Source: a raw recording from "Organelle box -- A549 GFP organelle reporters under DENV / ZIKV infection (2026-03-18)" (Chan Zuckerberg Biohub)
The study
Live A549 human lung adenocarcinoma cells, each well carrying one GFP-tagged organelle marker, were imaged in 3D every 6 h on a spinning-disk confocal, in two uninfected wells, a Dengue-virus well and a Zika-virus well. The collection pairs organelle reporters with label-free phase to follow cells under infection.

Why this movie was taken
It is one of 9 Zika fields (well D2) with the TOMM70 marker; 16 uninfected and 8 Dengue fields share the marker. It was not chosen for what it shows and may be uneventful. Left, grey: GFP-TOMM70 (mitochondrial outer membrane), a maximum projection that may not span the cells' whole depth, gamma 0.7; the brightest parts can saturate. Right, grey: phase reconstructed from brightfield, one plane. 0.353 µm per pixel. Four frames, at 0, 6, 12 and 18 h after the first; filming began a few hours after virus was added, dose not given. No channel reports which cells are infected. Cells can move, divide or detach unseen between frames. Bleaching, drift and focus are uncorrected; fields of one well may overlap and are not independent replicates.

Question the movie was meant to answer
Do the mitochondrial marker's distribution and brightness, or the cells' number and shape, change over 18 h in the Zika well, and does any change differ from uninfected wells?

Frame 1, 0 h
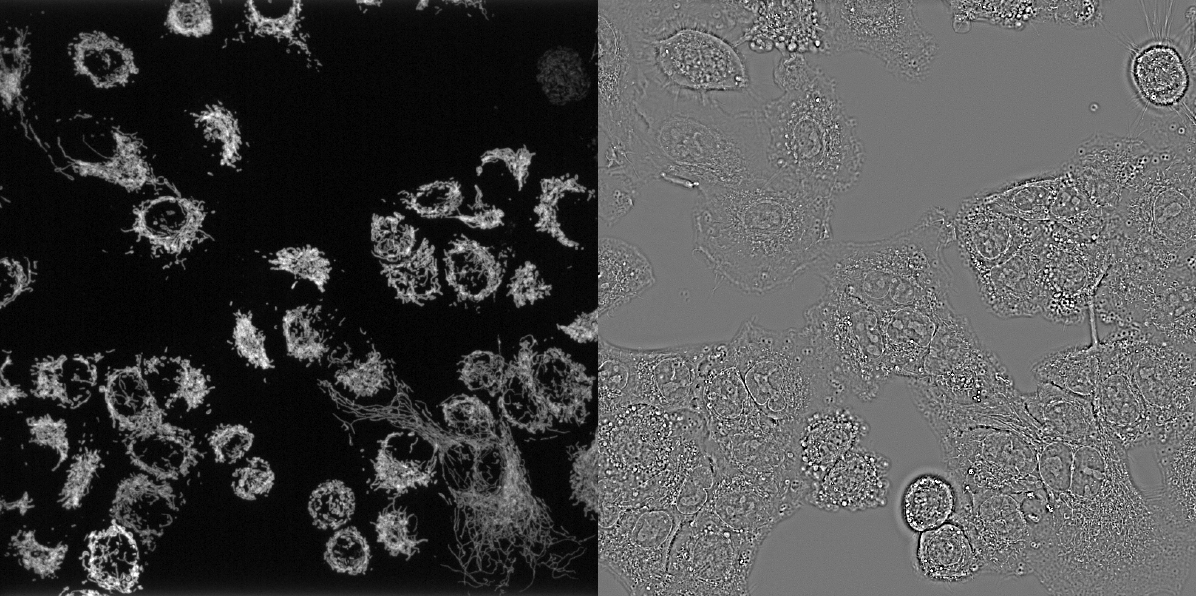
These A549 cells are lung epithelial cells whose mitochondria grow, fuse, divide and travel along microtubules. TOMM70 sits in the mitochondrial outer membrane, where it receives chaperone-bound precursor proteins for import, so the GFP tag outlines the network but does not report its membrane potential. In other work TOMM70 also helps antiviral MAVS signalling, and Zika, which replicates on remodelled ER, has been reported to elongate or fragment mitochondria depending on the cell type and stage. The experiment asks whether network shape, marker level or cell survival shifts over 18 h.

A few hours into exposure, most cells look well attached, in flat islands with open substrate between them. Their mitochondria crowd around the nucleus as rings or one-sided caps of short tubules, leaving the thin lamellae nearly empty. One very spread region instead carries long, filamentous mitochondria far into its periphery, so network form already varies between cells. Two touching rounded cells may be recent daughters; two granular, compact neighbours could be stressed. A lone round cell held by retraction fibres is probably in mitosis, though it could be detaching; its faint TOMM70 may reflect height above the projected slices. None of this identifies infection, so this frame serves as the baseline.

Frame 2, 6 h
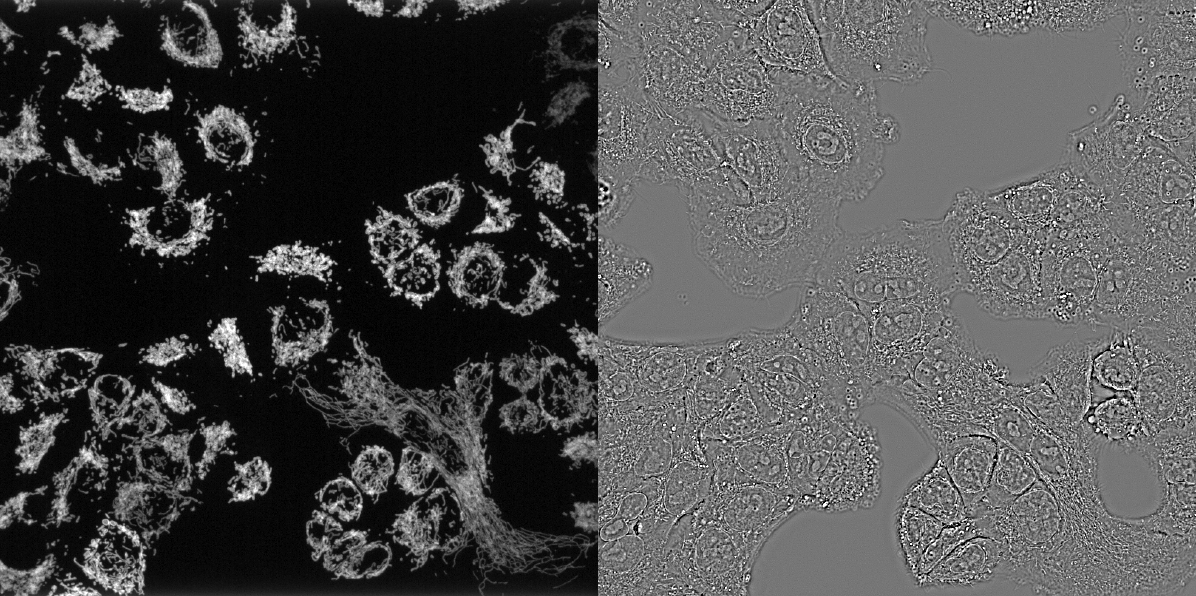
The cells are still spreading and several have probably divided, with no clear sign of death. The round cell held by retraction fibres is gone, and two dim TOMM70 networks, still less than half as bright as most others, now lie in flat cells close by. They are probably its daughters, which favours mitosis over detachment and suggests the earlier faintness was low marker expression rather than height. The touching rounded pair has given way to a tight cluster of at least three wedge-shaped cells, so at least one of the two may have divided. In the upper-left island a domed granular cell and the flat cell beside it have each been replaced by two adjoining cells, again probably daughters. Another compact, paired set toward the right edge may be newly divided. Of the two granular neighbours, the one at the free edge stays densely beaded with refractile granules while its partner merges into the island, so stress remains possible there.

In several cells of the upper islands, short tubules have become stubbier rods and dots, still packed beside the nucleus. Fission probably outpaces fusion there. Some of these cells look like recent daughters, and mitochondria in other cells fragment on entering mitosis (PMC3542011), so division may explain part of it; infection, imaging stress or ordinary variation could each add to it. The very spread region keeps its long filaments, now gathered into an elongated band, probably following microtubules as the cell changes shape. So any fragmentation is not uniform.

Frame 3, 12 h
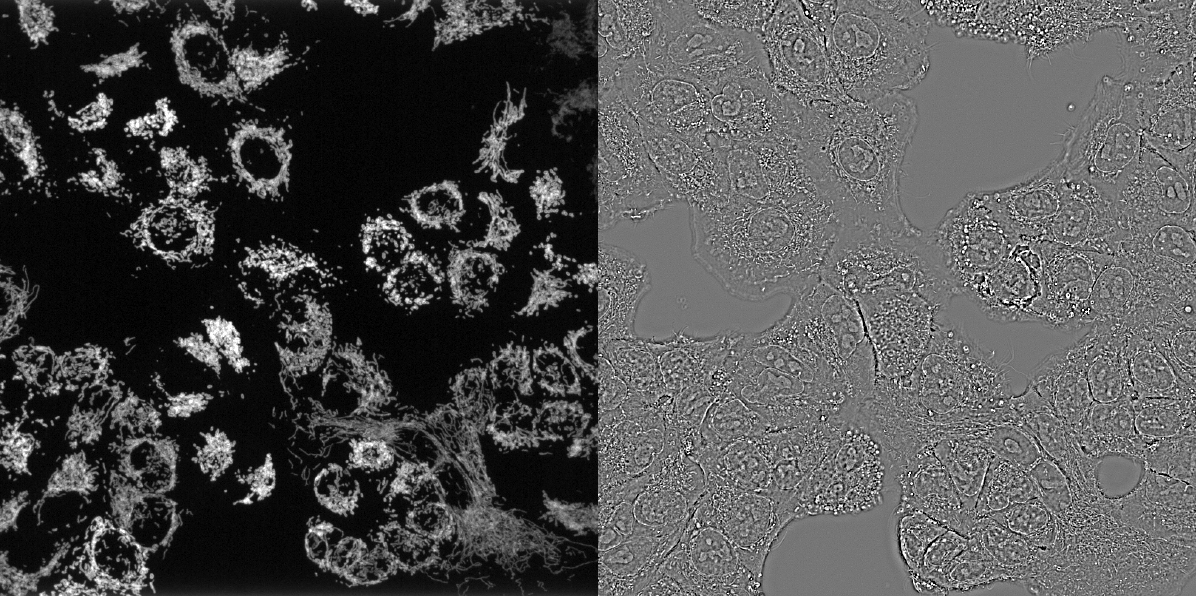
The monolayer is still healthy enough to spread: the cells around the small gap on the lower right have closed about four fifths of it, from roughly 300 to 65 µm², and the compact pair beside it has flattened into its island, which supports recent division. I see no clear detachment or death. The cell at the free edge of the left-hand island stays densely granular, and its mitochondria have drawn into one of the brighter caps of the field.

Mitochondrial form is diverging further between cells. In the upper-left island, several networks have contracted into dense clumps of short, thick pieces, among them the two cells that probably came from one domed parent; clumping this long after a likely division is harder to blame on mitosis. In two adjoining cells of the right-hand island, tubules have become coarse, separated grains. Both cells look granular in phase, and one has gained a thick, sharply refractile border, so stress is possible. Fission or swelling could produce these forms, and Zika could drive either, but neither is specific to infection.

Other cells argue against a field-wide collapse. A ring-shaped network stays tubular, the former horseshoe now encircles its nucleus, a cell at the open edge of the right-hand island extends longer tubules, and the very spread region keeps its filaments. TOMM70 shows no uniform loss, although brightness is uncorrected.

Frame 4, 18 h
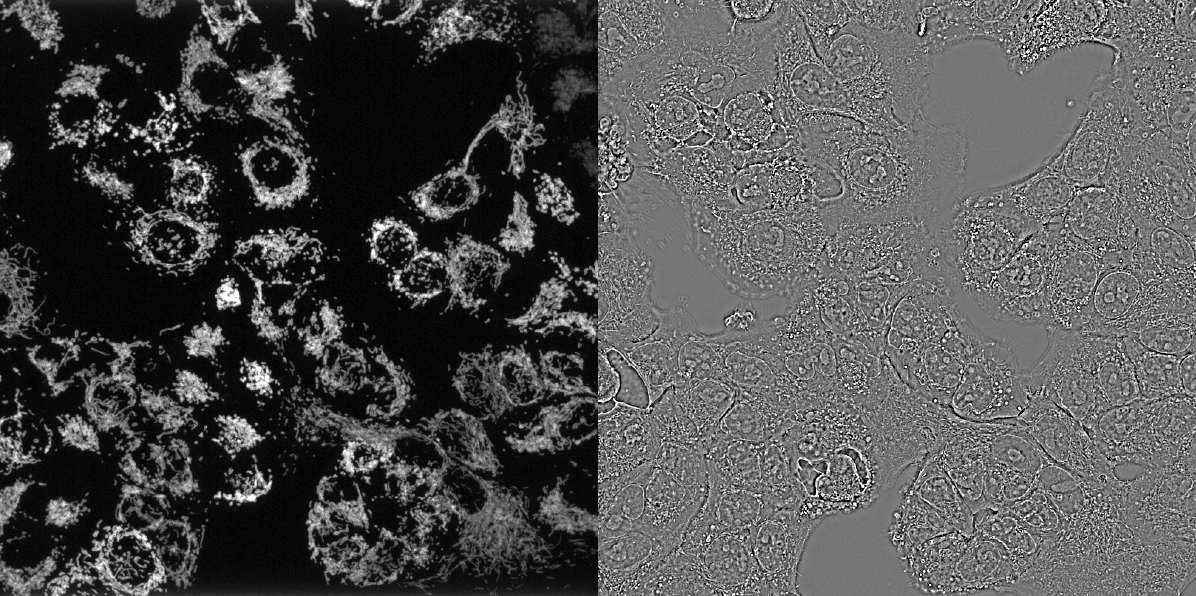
Damage has become more plausible in a few cells, though most remain attached. The clearest case is at the left border of the field: a cell that was spread, with a long mitochondrial network, has been replaced by a heap of refractile vesicles with thin fibres still tethered to its neighbours and TOMM70 packed into one compact bright knot. It probably retracted and blebbed, as dying cells do, but a different cell moving in is not excluded. In the two upper-left neighbours that probably share a parent, the clumped mitochondria have scattered into coarse grains and thick refractile borders have appeared around both cells. The granular cell above the lower gap has also developed thick, folded refractile contours, while its mitochondria stay bright in an arc. Retraction, vacuolation or an overlapping cell could explain those contours. A vesicular remnant without visible TOMM70 in the left gap may be debris whose origin I cannot trace.

The very spread region now loses most of its long filament bundles; shorter, tangled tubules take their place, so shortening has reached the cells that had kept the longest mitochondria.

The course is not one-way. In the right-hand island the thick border is gone and the paired cells keep ring-shaped networks with fewer loose grains, so their earlier stress has not led to visible death. A large cell's mitochondria lengthen around its nucleus, probably through fusion, and a neighbour at the open edge lines up long mitochondria along its curved free margin. Zika has been reported to cause ER-derived vacuolation (PMC6971992) and mitochondrial fission (PMC7785723), but nothing here identifies which cells are infected.

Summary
A549 cells keep mitochondria in balance through fusion, fission and microtubule transport; TOMM70 outlines this network. At 0 h most cells held short tubules around or beside the nucleus, while one very spread region, possibly more than one cell, carried long filaments. By 6 h the lone rounded cell had given way to two flat, dim networks, probably its daughters, and other cells in the upper-left island and the rounded pair had probably divided too. Several networks in the upper islands became rods and dots. Cells kept spreading, and by 12 h some networks were dense clumps or coarse grains while others stayed tubular. By 18 h a cell at the left border, spread at 12 h, was a heap of vesicles with a compact TOMM70 knot; coarse grains and refractile borders marked two likely sisters in the upper-left island; a long-granular cell showed thick folded contours; and a vesicular remnant lay in the left gap. Two grainy cells of the right-hand island kept rings with fewer loose grains, and the sharp border there was gone. Most of the spread region's long bundles gave way to shorter, tangled networks. Overall, the cells diverged without collapsing together.

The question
The movie answers partly. Mitochondrial distribution and form change in individual cells: rods, clumps and grains appear in some, lengthened networks in others. Over the whole field, the share of mitochondrial area in short separate pieces rises only from about 7 to 11%; it also rises, less steeply, in three uninfected fields (for example 6 to 9%), so it does not clearly separate the wells. Mean TOMM70 brightness inside mitochondria stays within about 10% of its start, with no consistent loss; bleaching and focus are uncorrected. Cells cover more substrate, bare area falling from about 23 to 8% of the field, helped by probable division, and uninfected cells close their gaps too, so early spreading shows no visible block. What may differ is the late change in cell surfaces. Between 12 and 18 h the area of strongly refractile contours rises 1.6- to 1.8-fold here and in two other Zika fields, but is steady or falls in the three uninfected fields. Thick folded or vesicular cells are conspicuous in the Zika fields; the uninfected fields show isolated refractile or granular cells but no such rise. That fits an early effect of infection, but it rests on one infected well, the three Zika fields are not independent, and no signal shows which cells are infected. Widespread death is absent, as expected if death comes late: in neural stem cells Zika fragmented mitochondria by 24 h but killed only after 48 h (PMC7785723).

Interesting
1. TOMM70 level seems to be inherited. The dim round cell at 0 h precedes two dim networks, which at 18 h still lie near the same edge at less than half the usual brightness. Expression may be stably low or partly silenced in that lineage. Confidence is moderate; frequent imaging through division and GFP sorting would test it.

2. Filamentous networks are about half as bright as most clumped ones. Higher reporter expression could promote clumping, or thin filaments may simply stack less in projection; the two upper-left sisters dim as their clumps scatter, which favours stacking. Confidence is low. Measuring integrated GFP against network length in uninfected cells, and titrating expression, would separate these.

3. Some cell states persist or are shared by kin. One of the granular pair from 0 h appears to stay granular at 6 and 12 h and shows folded contours at 18 h, and the two grainy, refractile cells at 18 h are probably sisters from one domed, granular cell at 0 h. Early granularity might mark cells that later vacuolate, and a parent infected before division could pass virus to both daughters. Identity is uncertain and confidence low. Imaging every few minutes, with viral-envelope staining, an ER marker and a death dye, would test progression and its link to Zika.

